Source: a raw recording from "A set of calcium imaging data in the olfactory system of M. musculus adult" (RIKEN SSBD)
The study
In vivo two-photon GCaMP imaging of the adult mouse olfactory system, at sensory neuron cell bodies, their axon terminals in glomeruli, and mitral/tufted cells. The collection compares activity during nasal airflow (natural breathing, artificial sniffing or continuous flow) and during odors at several dilutions.

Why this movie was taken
One odor recording of many, acetophenone 1:100 (dilution inferred from the file name), in a living, tracheotomized mouse with artificial sniffing, one cycle per 0.6 s (inferred). GCaMP3 reports calcium in mitral/tufted cells (dendrites in glomeruli, inferred). Both panels show the same 509 x 509 µm field, 1.99 µm per pixel. Left: gray fluorescence, fixed contrast, lightly smoothed. Right: dF/F against the mean of 48-53 s, blurred 4 µm: black no change, red +30%, yellow +80%, white +150% or more, blue -25%, cyan -50%. There are 88 frames, 0.429 s apart (3-frame running mean), from 39.9 to 77.3 s of an 81 s recording. Stimulus times are not recorded; onset at about 55 s is inferred from other trials of the series, and offset is unknown. No motion or bleaching correction; detector offset not subtracted. Sniffs cannot be resolved; fast flicker or banding may be aliasing.

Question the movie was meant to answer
Does fluorescence change across the field around the inferred odor time, and if so where, when and in which direction?

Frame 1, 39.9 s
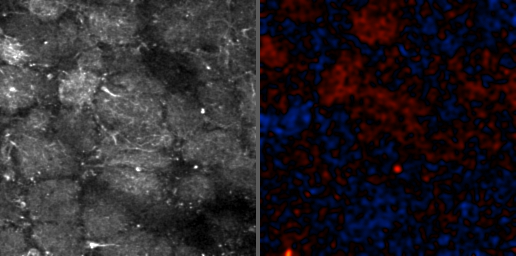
The mouse's olfactory bulb is being filmed at the glomerular layer, where sensory neurons from the nose hand their signal to mitral and tufted cells. In the mouse generally, axons of sensory neurons carrying the same odorant receptor converge on one or a few glomeruli. There they release glutamate onto the apical dendritic tufts of mitral and tufted cells, while local interneurons inhibit both sides of the synapse. GCaMP3, here probably in those tufts, brightens when depolarization lets calcium in. The tufts fill rounded glomeruli roughly 50-130 µm across, separated by dimmer borders that probably hold interneuron cell bodies and vessels, and fine bright dendrites run through and between them.

Acetophenone should soon reach the nose on artificial sniffs, which alone can drive these cells because many sensory neurons also respond to airflow. The experiment asks which glomeruli the odor excites and which it suppresses.

For now the system is in its pre-odor state. Most of the field differs from the later reference period only by noise, but a few whole glomeruli sit modestly above it and one near the left edge sits below. That glomerulus-shaped pattern suggests slow, ongoing differences in activity, although drift or bleaching could contribute. An isolated bright punctum may be slight movement rather than calcium.

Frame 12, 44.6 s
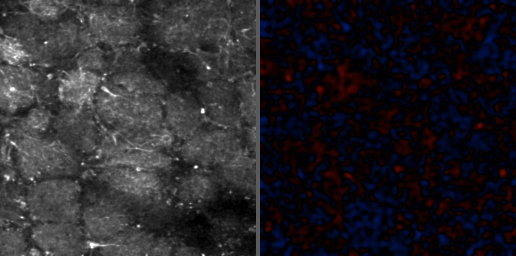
The glomeruli are settling toward a common resting level before the odor, and not all in the same direction. A small left-edge glomerulus that began almost 10% below reference climbs back over about 4 s, while several that began above it, including the bright one left of centre, fall, most of them within the first second or two. The bright one keeps a faint excess. Bleaching alone would only dim them, so the opposite changes favour independent slow shifts in mitral/tufted calcium, probably from varying sensory input and local inhibition, though slight focus drift could contribute. Convergence is partly expected as time approaches the reference window.

One glomerulus near the right edge rises weakly, by about 5%, at 41.6 s and again at 42.9 s, then is back at reference by 43.8 s. Its whole-glomerulus shape suggests its tufts share a brief input, perhaps spontaneous or airflow-driven, but the rise is small and sniff aliasing could produce it. No sustained response has begun.

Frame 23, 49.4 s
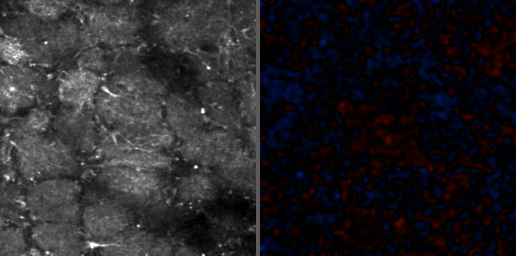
The mitral/tufted tufts are still at rest before the odor, but this rest is restless: individual glomeruli brighten weakly at different times and then fade. The bright glomerulus left of centre nearly loses its excess at 45.5 s, regains it by 46.3-46.8 s and is back near reference by 48.5 s. A glomerulus at the top rises at 47.6 s and is gone at 48.5 s, when tissue near the upper right edge rises instead. By 49.4 s that rise is weakening, the large central glomerulus is faintly up and the larger of the left-edge glomeruli slightly down.

So "settling to a common level" was too simple; the bright glomerulus fluctuates. Because neighbours do not change together, bleaching or a uniform focus shift is unlikely. Probably each glomerulus receives its own varying airflow-driven or spontaneous input, shaped by local inhibition. The changes are only a few percent, however, close to noise, and sniff aliasing could produce some of them. Nothing is sustained, so this flicker is the baseline an odor response must exceed.

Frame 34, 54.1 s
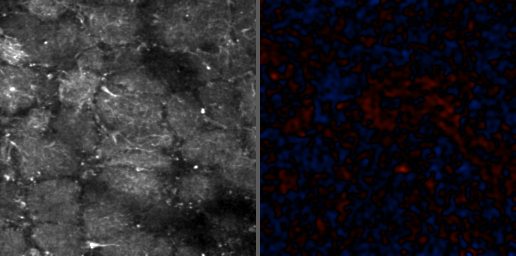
The tufts are still in their restless pre-odor state, but one glomerulus just right of the large central one now shows a clear fluctuation. Its GCaMP3 signal begins to rise around 51.9 s, reaches about +5% at 52.4-53.2 s, and is weakening by 54.1 s. By then the upper part of the central glomerulus is faintly up and the bright one left of centre slightly down.

A rise and fall over about 2 s suggests that mitral/tufted tufts sharing this glomerulus received a brief burst of airflow-driven or spontaneous input, with local inhibition perhaps helping end it. It precedes the inferred odor onset and fades, so it is probably not the acetophenone response, though the true onset is unrecorded.

The quiet at 50-52 s is partly built in, because this is the reference window. The tissue stays in register and as sharp as before, including the fine dendrites near the upper right, so movement does not explain the earlier rise there.

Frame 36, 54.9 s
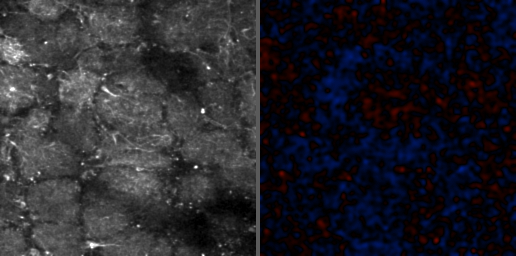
The field has reached the inferred odor time without a clear acetophenone response, and the balance is tipping slightly downward. The glomerulus right of the large central one finishes its brief rise, leaving only scattered traces by 54.9 s, which supports reading it as a passing input to its tufts. The central glomerulus remains patchily and weakly up, after dipping at 54.5 s.

The bright glomerulus left of centre stays below reference, and the dip now reaches the small neighbour above it. From 54.5 s, tissue below the central glomerulus also dims faintly. Calcium in these tufts has probably fallen a little, through weaker airflow-driven input or more inhibition from local interneurons. It could be the first sign of odor-evoked suppression, but it is as small as earlier flicker, and a slight focus shift or sniff aliasing could also produce it. Only persistence would separate these.

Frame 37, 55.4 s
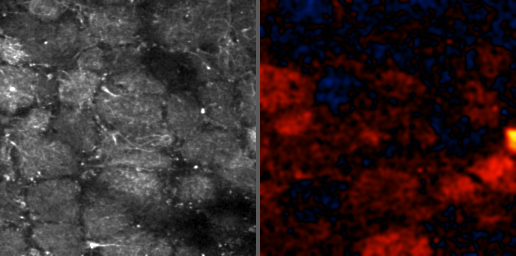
The acetophenone response has probably begun: within one frame step, mitral/tufted tufts in several separate glomeruli take in calcium together. GCaMP3 rises most in a glomerulus cut off by the right edge, already near +80% and visibly brighter in raw fluorescence. Its two neighbours below, one at the bottom centre, the left-edge glomerulus and a small one beneath it rise by roughly 15-25%. This exceeds the earlier flicker and fills whole glomeruli, as expected if sensory axons with odor-sensitive receptors release glutamate onto their shared tufts. Unequal strengths probably reflect different receptor sensitivities; the running mean blurs the exact onset.

A weaker, diffuse rise spreads below the central glomerulus, so the dimming there at 54.9 s was passing rather than early suppression. The bright glomerulus left of centre still stays a few percent below reference, and tissue at the upper left now dips, perhaps through lateral inhibition, though neither exceeds pre-odor flicker. The rises, at least, are too strong and too glomerulus-shaped for a focus shift.

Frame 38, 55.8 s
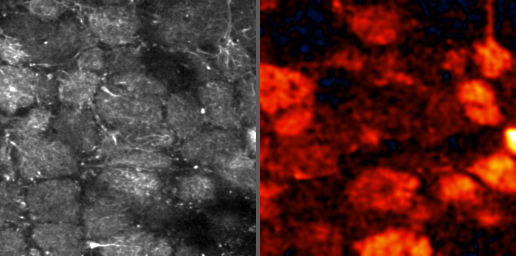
The acetophenone response is strengthening and recruiting more glomeruli, which makes brief spontaneous flicker an unlikely explanation. Mitral/tufted tufts in the right-edge glomerulus now reach about +150%, while its two lower neighbours and the bottom-centre glomerulus climb well beyond +30%. The glomerulus below the central one, only diffusely up before, now fills to its border.

Other tufts join about one frame later: a two-lobed glomerulus near the right edge, one at the top, and one at the upper right, where a dendrite running into the branched tuft brightens with it. Calcium probably enters that cell's trunk as well as its tuft, perhaps with spikes, though slight tissue movement could sharpen it. The later recruits may have less sensitive receptors or need another sniff.

The large central glomerulus stays near reference, so the drive is selective. The bright one left of centre has mostly recovered and the upper-left dip is weaker, so my suggestion of lateral inhibition there loses support.

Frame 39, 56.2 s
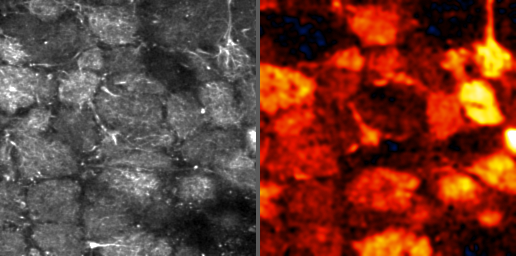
The response to acetophenone is still growing almost everywhere, but late recruits now gain fastest while several early responders slow. Tufts in the two-lobed glomerulus near the right edge jump from roughly +40% to about +90%, passing the right-edge glomerulus's lower neighbours, which gain only about 10-25 points to about +65%. The branched tuft at the upper right climbs to about +80% and its dendrite to about +35%, so tissue movement now explains that rise poorly.

Other tufts fill to their borders: small glomeruli above the large central one, one beside the upper-right tuft, the bright one left of centre, now about +20%, and the one right of centre that flickered before the odor. These probably have less sensitive receptors or need input summed over another sniff; the running mean softens the timing. The left-edge glomerulus and its surroundings also keep rising, to about +50%.

Tufts in the central glomerulus stay within 10% of reference, yet a star-shaped branch point and its process along its lower-left border, and strands on its upper edge, brighten. These probably belong to tufted or other mitral/tufted cells serving driven neighbours. Local inhibition may help keep the central tufts quiet, but weak receptor input would suffice.

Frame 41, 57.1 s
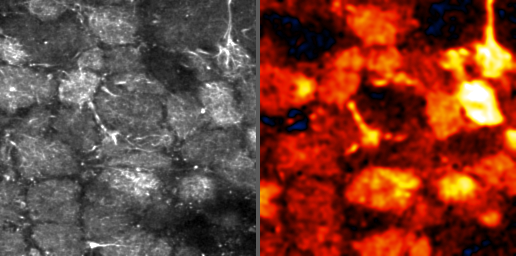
The acetophenone response is splitting in time: most of the earliest responders are already losing calcium while later recruits keep gaining it. GCaMP3 falls in the right-edge glomerulus, its immediate lower neighbour and the bottom-centre one. The small glomerulus under the left-edge one drops from about +35% to around rest in under a second, with patches already below it. Odor offset fits poorly, since tufts in the two-lobed glomerulus now exceed +150% in places, the branched tuft has risen to about +110%, its dendrite still brightens, and the glomerulus left of centre nearly doubles its rise. Probably local interneurons, recruited by strong early input, now restrain these tufts or the sensory terminals; adapting receptor input could do the same.

The left-edge glomerulus also fades, except at its inner end, which brightens. That end is probably a separate small glomerulus I had merged with it.

The star-shaped branch point and its process brighten along their whole length, while the central tufts beside them stay within about 10% of reference, so the two probably receive different inputs.

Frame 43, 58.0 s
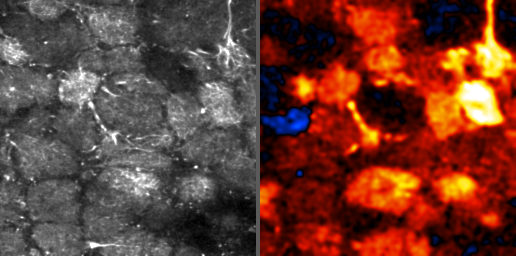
The acetophenone response is dividing into sustained excitation and true suppression. Mitral/tufted tufts in the small glomerulus under the left-edge one pass below rest by 57.5 s and average about -15% by 58.0 s, with the dimming filling the glomerulus to its borders. The left-edge glomerulus loses its remaining excess over the same two steps and reaches reference. Its inner end stays near +80%, strong support for a separate small glomerulus. The right-edge glomerulus and its lower neighbour also fall steeply, and the small glomerulus above the bright one left of centre collapses from about +45% to +10%.

Decay of an odor-evoked rise would only return tufts to rest, so the undershoot means ongoing calcium, probably airflow-driven, has been cut. Local interneurons are one candidate. However, in other mice suppression of mitral/tufted calcium mostly came with reduced glutamate input [PMC8059884] and survived block of GABA-B receptors on sensory terminals [PMC8578712], so a loss of excitatory drive fits at least as well.

Meanwhile the two-lobed glomerulus stays at the display ceiling in places, and the branched upper-right tuft, the star-shaped process and the glomerulus below the central one hold nearly steady. This persistence argues against complete odor removal, though calcium and GCaMP3 decay slowly.

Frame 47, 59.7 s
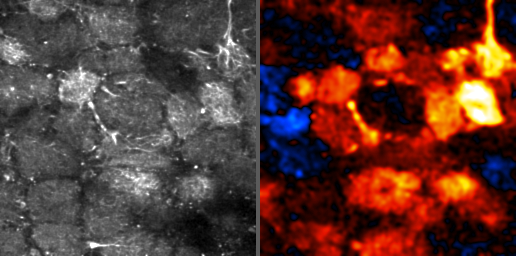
Suppression is spreading to more glomeruli while the strongest late responders hold their calcium. The large glomerulus below the first suppressed one, still about +13% at 58.0 s, crosses zero around 58.4-58.8 s and averages about -5% by 59.7 s, while the first one deepens to about -25%. The outer part of the left-edge glomerulus sinks to about -6%. The right-edge glomerulus's lower neighbour, an early responder, slides from about +17% to -8% over the same period, and the small glomerulus above the bright one left of centre falls slightly below reference.

All of these were excited first, some only modestly, and the new dips are still small. Inhibition spreading from active glomeruli through local interneurons could cause them, but so could sensory input that adapts below its airflow-driven resting level. The large central glomerulus, which was hardly excited, shows only faint, patchy dips, so suppression is selective.

The two-lobed glomerulus barely changes and the branched upper-right tuft loses little. The top glomerulus and the one below the central one weaken, so excitation is narrowing to fewer glomeruli, which would sharpen contrast in the bulb's output.

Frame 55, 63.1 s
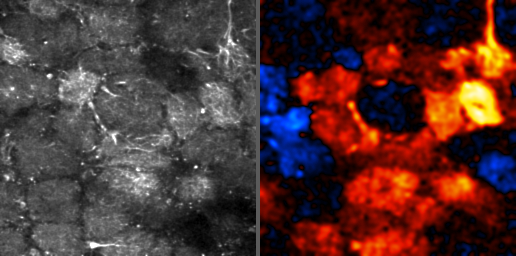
The response is adapting slowly while suppression deepens in several glomeruli. Mitral/tufted tufts in the two-lobed glomerulus slip below the display ceiling to roughly +100%, the small glomerulus at the left-edge one's inner end falls from about +65% to +40%, and the top one fades from about +20% to +7%. These declines take seconds, with no sharp common drop, so they probably reflect adapting sensory input or growing inhibition; odor offset should have produced a faster, more synchronous fall.

The right-edge and large left glomeruli deepen to about -10% or a little more, the first suppressed one holds near -25%, and the small glomerulus above the bright one left of centre becomes recognisably suppressed, reaching about -8%. Tufts in the large central glomerulus dim by only 2-3%, no more than their pre-odor flicker, while the processes along its borders stay elevated. Clear suppression is therefore still confined to glomeruli that were first excited. Bleaching or drift could add to the slow dimming, but the bottom-centre glomerulus and the tissue beside the star-shaped process hold nearly steady, so neither explains the pattern alone.

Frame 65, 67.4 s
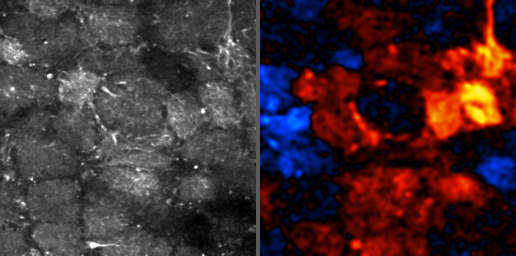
The acetophenone response keeps adapting slowly until about 66.6 s, then excitation drops more abruptly in part of the field. The small glomerulus above the central one fades to about +17% and the two-lobed one from about +100% to +80%. Tissue beneath the glomerulus below the central one gains weakly by 66.6 s, by about 5%, perhaps late recruitment of neighbouring tufts. Between 66.6 and 67.4 s, calcium falls together in that tissue, in the glomerulus above it, in the band under the central one, and most of all in the bottom-centre glomerulus, which halves from about +30% to +14%.

Such a shared drop suggests that a common drive weakened, possibly at odor offset. However, the two-lobed glomerulus, the one beside it and the upper-right tuft with its dendrite remain strongly elevated. Suppression on the left and right edges also persists, so the network has not reset. Slow decay could explain this lag, but a single lower sample could also reflect sniff aliasing or slight focus drift; only persistence would decide.

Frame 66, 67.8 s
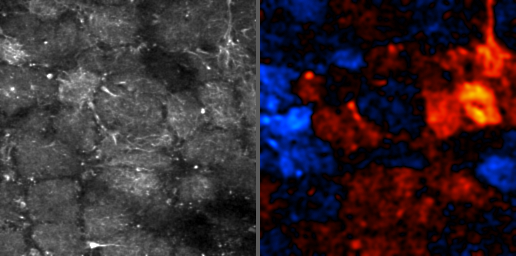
The drop in excitation is continuing and now reaches the strongest responders, which makes acetophenone offset likely. Mitral/tufted tufts in the two-lobed glomerulus and the one beside it lose about a third of their excess calcium in one step, as do the branched upper-right tuft and its dendrite. The bright glomerulus left of centre falls nearly to reference and the band under the central glomerulus dips just below it. The star-shaped branch point loses half of its excess, yet the far end of its process, or a small cell lying there, gains slightly, from about +25% to +35%.

A single low sample should not keep lowering the running mean, so sensory drive has weakened over more than one sample. In another acetophenone trial of the same field the excitation drops at the same moment, as expected for the end of a timed stimulus rather than chance or sniff aliasing. The suppressed left and right-edge glomeruli barely change, which argues against uniform dimming. Their lack of rebound suggests that inhibition, or reduced airflow-driven input, outlasts the loss of excitation. The remaining excitation probably includes slow calcium and GCaMP3 decay.

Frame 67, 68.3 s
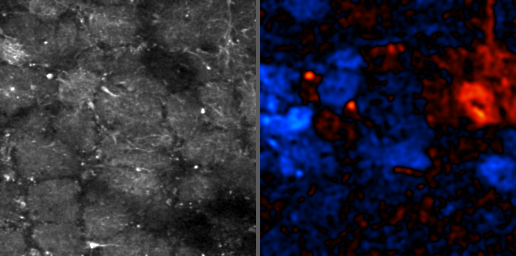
The loss of excitation is now nearly field-wide, as expected if acetophenone has left the nose. Mitral/tufted tufts in the two-lobed glomerulus fall from about +50% to +30%, and those beside it from about +27% to a trace. The branched upper-right tuft and its dendrite fade together, while the bottom-centre glomerulus and the one below the central one return to or just below reference.

Some tufts overshoot rest: the bright glomerulus left of centre drops to about -13%, the band under the central glomerulus to about -15%, and the star-shaped branch point slips below reference too. Inhibition, or weakened airflow-driven input, probably outlasts the odor drive there. The left and right-edge glomeruli stay suppressed without rebound.

Against this fall, two spots about the size of a cell body rise: the far end of the star-shaped process, to about +40%, and one beside the left-edge group, to about +45%. Both do the same in another trial of this field, so they may be off-responses, like those known in cells around glomeruli [PMC3578271], although their cell type is unknown. The star-shaped cell and upper-right dendrites stand out less because their calcium has fallen; the tissue has hardly moved.

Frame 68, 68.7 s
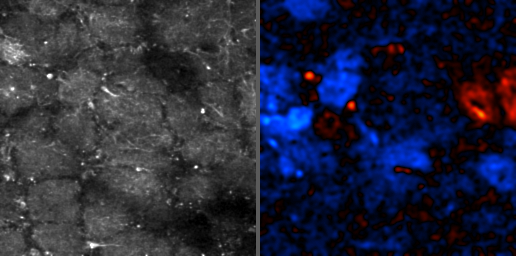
Most of the acetophenone-driven excitation is now gone, and mitral/tufted tufts in several glomeruli are passing from recovery into undershoot. GCaMP3 in the branched upper-right tuft and its dendrite returns essentially to reference, and the glomerulus beside the two-lobed one loses its last trace. The two-lobed glomerulus falls to about +15%. The bright glomerulus left of centre sinks to about -21%, its small upper neighbour to about -15%, and the star-shaped branch point to about -20%. Because these tufts were excited earlier, slow GCaMP3 decay alone cannot explain the undershoot; lingering inhibition or weakened airflow-driven input probably cuts their baseline calcium.

Within the two-lobed glomerulus one thin process still holds up to +60%, so calcium is cleared more slowly in that dendrite than in the tufts around it. Separate tissue at the field's edge beside it starts to brighten, to about +15% and +30% in its brightest part. Both the slow process and the edge rise recur in the same places in another acetophenone trial, so they are features of the response rather than tissue shift; the edge may be released from inhibition or respond to the odor's end. The left-edge suppression persists.

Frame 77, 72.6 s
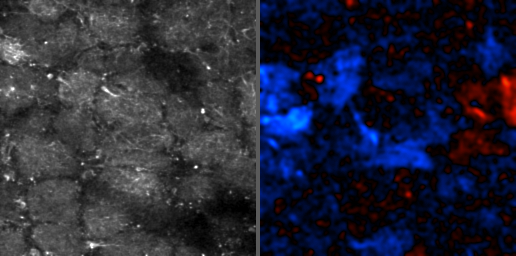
The odor-driven excitation has largely gone, and the glomeruli are now returning to rest at very different rates. Mitral/tufted tufts in the right-edge suppressed glomerulus regain most of their baseline calcium, mainly after 71 s, and a small glomerulus at the upper-left border also recovers. The left-edge group, the star-shaped cell and the band under the central one stay low about 5 s after the drop began, while the bright glomerulus left of centre has barely begun to recover. Uniform bleaching would not produce this mixture, so inhibition or reduced airflow input probably lingers locally.

New undershoots of about 8% appear by 70 s in two former responders, the branched upper-right tuft and part of the bottom-centre glomerulus.

Tufts in the glomerulus just below the two-lobed one rise to about +10% by 71.7 s, perhaps from returning airflow drive or release from inhibition. Pre-odor flicker was nearly as large. The two-lobed glomerulus keeps fading, with its slow process. The separate tissue at the field's edge climbs to about +20% at 70-70.4 s and then holds near +17%. The same delayed rise appears in another trial, which makes an odor-locked off-response or disinhibition more likely than flicker. The two cell-sized spots that rose at the drop fade, one to reference and one to about +20%.

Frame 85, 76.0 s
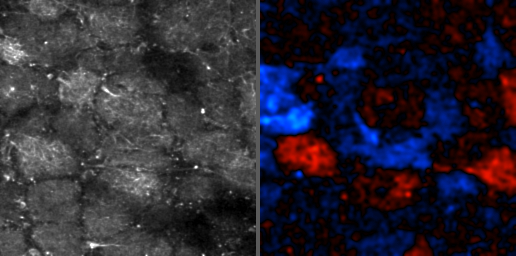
Two glomeruli that had been suppressed during acetophenone are now overshooting rest. Mitral/tufted tufts in the large left glomerulus, still about -5% at 73 s, brighten patchily by 73.9 s and reach about +18% across their whole territory by 76.0 s, still climbing. The lower right-edge glomerulus, the suppressed one that recovered earlier, rises from 74.3 s to a similar level. The gradual rises suggest release from inhibition plus returning airflow drive, perhaps with rebound excitability. In another acetophenone trial of the same field the large left glomerulus rises at the same time, so a chance spontaneous input is unlikely there. The right-edge one then only partly recovers, so its overshoot is less dependable.

The bright glomerulus left of centre climbs nearly to reference, while the glomerulus below the central one rises weakly. The one just beneath the two-lobed glomerulus has lost its small rise. The left-edge group, the star-shaped process and the band under the central glomerulus stay low, and the glomerulus beside the two-lobed one has sunk to about -10%. Recovery therefore differs between neighbours.

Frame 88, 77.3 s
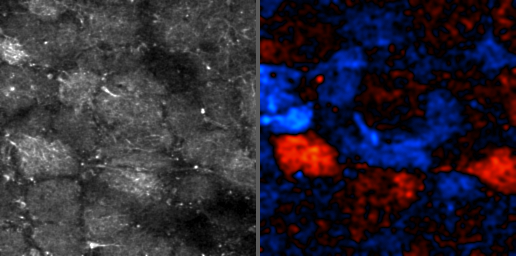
Mitral/tufted tufts in the two overshooting glomeruli are still gaining calcium at the end of the movie. GCaMP3 in the large left glomerulus climbs from about +18% to +28%, with its brightest parts above +40%, visibly brighter in raw fluorescence, and the lower right-edge one rises from about +20% to +25%. Tufts on opposite sides of the field gaining together after suppression favours rebound or returning airflow drive over separate spontaneous inputs, though it proves neither.

Recovery elsewhere is not one-way. The bright glomerulus left of centre falls again across its whole territory from 76.9 s, and a weaker rise higher on the right edge fades. These changes are about as large as pre-odor flicker, so ordinary fluctuation has probably resumed there. The left-edge group at about -17%, the small one beneath it at -28%, the star-shaped branch point at about -24% and the band under the central glomerulus at about -15% remain low about 10 s after excitation dropped. The network has therefore not reset. Another trial of the same field ends with the same glomeruli equally dim although both trials begin with them bright, so this is a slow, reversible after-effect of the response rather than bleaching; progressive drift is also unlikely.

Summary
In the mouse olfactory bulb, sensory axons excite mitral/tufted dendrites within each glomerulus, while local interneurons inhibit both. GCaMP3, probably in those tufts, showed each glomerulus acting largely as a unit. From 39.9 to 54.9 s the tufts flickered weakly and independently, by less than 10%. At 55.4 s several glomeruli gained calcium together, and by 56-58 s others joined, with parts of the two-lobed glomerulus exceeding +150%. Most early responders were already falling by 57.1 s, and one averaged -15% by 58.0 s. Suppression then spread to other glomeruli that had first been excited, but hardly touched the large central one, while late responders declined slowly. Excitation collapsed between 66.6 and 68.7 s, probably at odor offset, and several late responders sank below rest. A few small structures rose instead. Recovery was uneven: two suppressed glomeruli overshot rest from about 74 s, while the left-edge group stayed low to 77.3 s. Selective receptor input probably drove the excitation. Interneuron inhibition or reduced excitatory drive could explain the suppression; elsewhere, mitral/tufted suppression mostly accompanies reduced glutamate input [PMC8059884].

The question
Yes: fluorescence changes strongly, in both directions, glomerulus by glomerulus. Increases begin at 55.4 s at the right edge, left edge and bottom centre, then dominate the two-lobed glomerulus and branched upper-right tuft by 58.0 s. Decreases below reference are clear at 58.0 s in the small glomerulus under the left-edge one and widespread by 68.3 s. At 39.9 s changes are weaker and at 77.3 s most excitation is gone. Another acetophenone trial of the same field repeats nearly the same pattern and timing, including the drop at 66.6-68.7 s, whereas the pre-odor flicker does not repeat. The late dimming recovers between trials, so it is not bleaching. The movie answers where, when and in which direction clearly, but the cause only partly. Stimulus times are unrecorded, no odor-free trial is shown, and the running mean blurs onset by about one frame.

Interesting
1. Several glomeruli reverse sign: the small one under the left-edge glomerulus goes from about +35% to between -20 and -25% in about 2.5 s. The reversal is clear, its cause uncertain. In other mice such suppression survives GABA-B blockade [PMC8578712], so presynaptic inhibition is not the leading candidate. Imaging glutamate and calcium together in this glomerulus would separate lost input from inhibition of the tufts.

2. Two formerly suppressed glomeruli on opposite sides rise to about +25-30% by 8-10 s after excitation falls. Both were excited early. The left one does the same in the other trial, so it is probably linked to the odor; the right one only partly recovers there. This could be rebound or returning airflow drive. Repeated trials, with artificial sniffing stopped after odor, would help.

3. As the odor response collapses, two cell-sized spots and a strip at the right edge gain calcium, in this trial and the other. They may be off-responses, as known in cells around glomeruli [PMC3578271], or disinhibition. I am fairly sure of the event and unsure of the cells. Varying odor duration would show whether they follow offset.

4. The star-shaped cell and its process brighten beside a quiet central glomerulus, then its branch point stays about 25% below reference to the end, in both trials. It may belong to a neighbouring glomerulus. Single-cell filling with volumetric imaging would reveal its target.

